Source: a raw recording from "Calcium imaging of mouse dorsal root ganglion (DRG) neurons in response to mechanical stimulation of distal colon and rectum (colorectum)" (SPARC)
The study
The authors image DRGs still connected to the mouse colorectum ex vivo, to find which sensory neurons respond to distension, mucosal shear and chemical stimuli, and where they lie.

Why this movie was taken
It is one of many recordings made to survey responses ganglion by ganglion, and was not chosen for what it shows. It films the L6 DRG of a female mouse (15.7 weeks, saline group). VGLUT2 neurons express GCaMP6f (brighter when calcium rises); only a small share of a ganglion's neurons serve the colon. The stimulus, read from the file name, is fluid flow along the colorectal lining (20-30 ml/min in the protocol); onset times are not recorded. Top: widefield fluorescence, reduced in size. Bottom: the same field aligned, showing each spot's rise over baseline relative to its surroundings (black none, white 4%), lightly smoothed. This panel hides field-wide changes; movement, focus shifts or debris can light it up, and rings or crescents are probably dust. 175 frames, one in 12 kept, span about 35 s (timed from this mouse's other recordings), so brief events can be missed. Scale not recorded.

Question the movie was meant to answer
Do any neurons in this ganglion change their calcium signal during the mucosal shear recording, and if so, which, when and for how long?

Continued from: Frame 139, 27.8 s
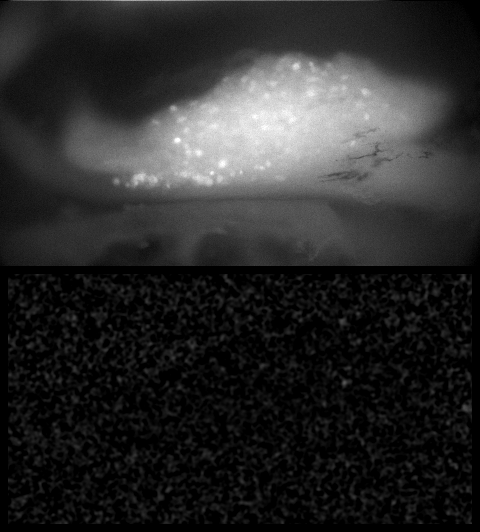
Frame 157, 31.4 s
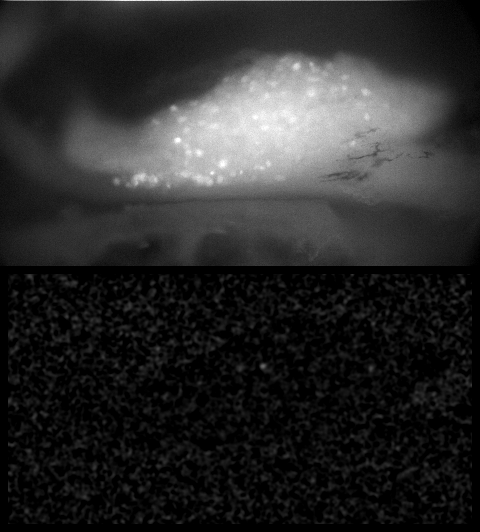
Weak, brief calcium loads keep moving between individual neurons, now mostly in the ganglion's centre, while the persistent neuron stays silent. The upper-edge soma toward the broad tapering end, almost clear at 27.8 s, brightens again at 28.0-28.4 s and is lost by 29.0 s. The whole ganglion shifts slightly from 27.8 to 29 s, so this second rise may be a further spike or partly movement. The weak deeper soma is still faintly visible at 29.0 s, when a small central cluster also appears. All are near background at 29.6 s.

A central soma then holds a very faint signal at 30.0-31.2 s and fades by 31.4 s, as its neighbour becomes the sharpest signal. That neighbour sits in the 29.0 s cluster and at the position of the weak central soma active around 13-16 s, so it is probably the same neuron firing again. Another soma, toward the broad end, is weakly raised from 30.8 s.

No neuron repeats the prolonged firing seen around 20-26 s. A faint diffuse signal at 31.4 s lies below the earlier tapering-end patch and outside the ganglion body, so movement is its likelier cause. Shear-evoked and spontaneous firing remain inseparable.

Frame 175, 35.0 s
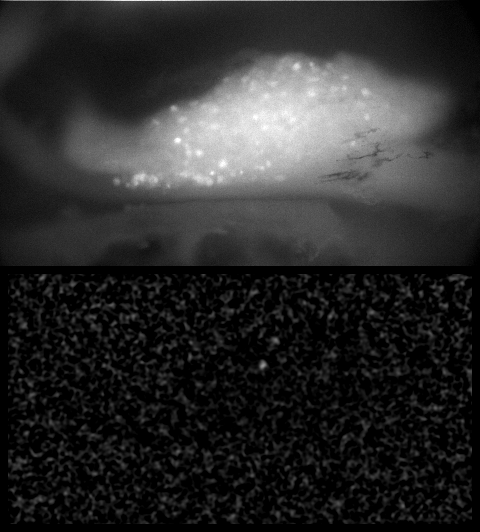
The recording ends with sparse, staggered firing, and the persistent neuron fires once more after about 7 s of silence. As the central neuron dims after 31.6 s, a soma toward the broad tapering end, weakly raised since 30.8 s, reaches a modest peak by 31.8-32.0 s, peaks again at 32.6 s and is a trace by 33.2 s, as a few spikes would produce. A diffuse central patch is raised around 33.0-33.4 s, probably from one or two deeper cells. The compact spot that appears deeper in the body at 33.8 s, peaks at 34.0 s and fades by 34.4 s occupies the persistent neuron's position, a single transient.

Two neighbouring central somata are raised at 34.2-34.4 s. By 35.0 s the lower is the sharpest signal, and it occupies the 31.4 s neuron's position, so that cell is probably firing again. Stronger grain throughout at 35.0 s makes its size uncertain.

Individual neurons therefore do change calcium, mostly for about a second per transient and often repeatedly. The persistent neuron fired the longest, but it was active from the first frame, and without flow timing no response can be attributed to shear over spontaneous firing.

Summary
Sensory neurons in this L6 ganglion carry signals from peripheral tissues to the spinal cord. When spikes invade a soma, voltage-gated channels probably admit calcium and GCaMP6f brightens. Throughout the 35 s, a small set of scattered neurons loaded and cleared calcium while most stayed at baseline. In the clearest cell, each transient rose within about 0.2 s and halved in about 0.5 s. One or a few spikes could explain this, since single action potentials are resolvable in such a preparation (PMC6513768). Two neurons were already raised at 0 s. The upper only decayed. The lower, persistent neuron fired about once a second until about 11 s, fell silent for 6 s, fired again from 18 to 26 s and once more at 34 s. A second neuron, in the narrowing half, gave six nearly equal transients at about 1.6, 3.6, 7.6, 9.9, 12.3 and 16.7 s, then none. A third, nearer the upper edge, peaked at 0.8, 5.8 and 7.0 s. Weaker central and broad-end somata recurred to the end. The diffuse patch at the broad tapering end (about 8-17 s) remains unresolved between deep cells and local movement.

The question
Partly answered. Individual neurons do change calcium: the persistent neuron (0-11 s with gaps, 18-26 s, 34 s), the narrowing-half neuron (six transients of about a second each, 1.6-16.7 s), the upper-edge neuron (0.8 and 5.6-8 s), a soma toward the broad end (on and off from about 9 to 20 s and at 27-29 s), and several weaker cells. The movie does not show that shear caused any of this. Flow onset is unknown, activity is present from the first frame, and no common onset or lasting recruitment appears. In a recording of the same field named as distension, the same five positions (the original pair, the narrowing-half, upper-edge and broad-end cells) also fire repeatedly. These cells are therefore either active without a specific stimulus or driven by both stimuli, like the muscular-mucosal afferents described elsewhere (PMC6513768), and are not shown to be selective for shear. Sparse sampling and small signals make durations and cell counts approximate, and the processed panel would hide a field-wide response.

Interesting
1. A few neurons fire repeatedly with cell-specific timing. The persistent neuron's peaks are mostly 0.6-1.8 s apart within each bout, and the narrowing-half neuron's intervals are near 2.0-2.4 s or twice that. This could be ongoing pacemaking, injury-related excitability or gut movement. Recurrence is fairly certain, rhythm is not, since the intervals are few. Record without flow at full frame rate, then block conduction in the nerve between colon and ganglion.

2. Some cells tend to fire together. A small soma beside the persistent neuron rose within about 0.4 s of the narrowing-half neuron at 1.6, 9.9, 12.3 and 16.7 s, though not at 3.6 or 7.6 s, and later fired alone. They are far apart, so shared input fits better than local coupling. By contrast, the immediate neighbour that rose with the narrowing-half neuron at 3.0-3.4 s did not do so again. The pattern was noticed after the fact, so confidence is low. Test whether pairs exceed chance in longer recordings, then apply a gap-junction blocker.

3. The brightest somata along the lower edge show no clear transients. They may be quiet afferents serving other organs, or cells with high resting calcium or a saturated or damaged indicator state. Their quietness is moderately certain. Stimulate the nerve electrically, apply high potassium, and trace colonic neurons retrogradely.

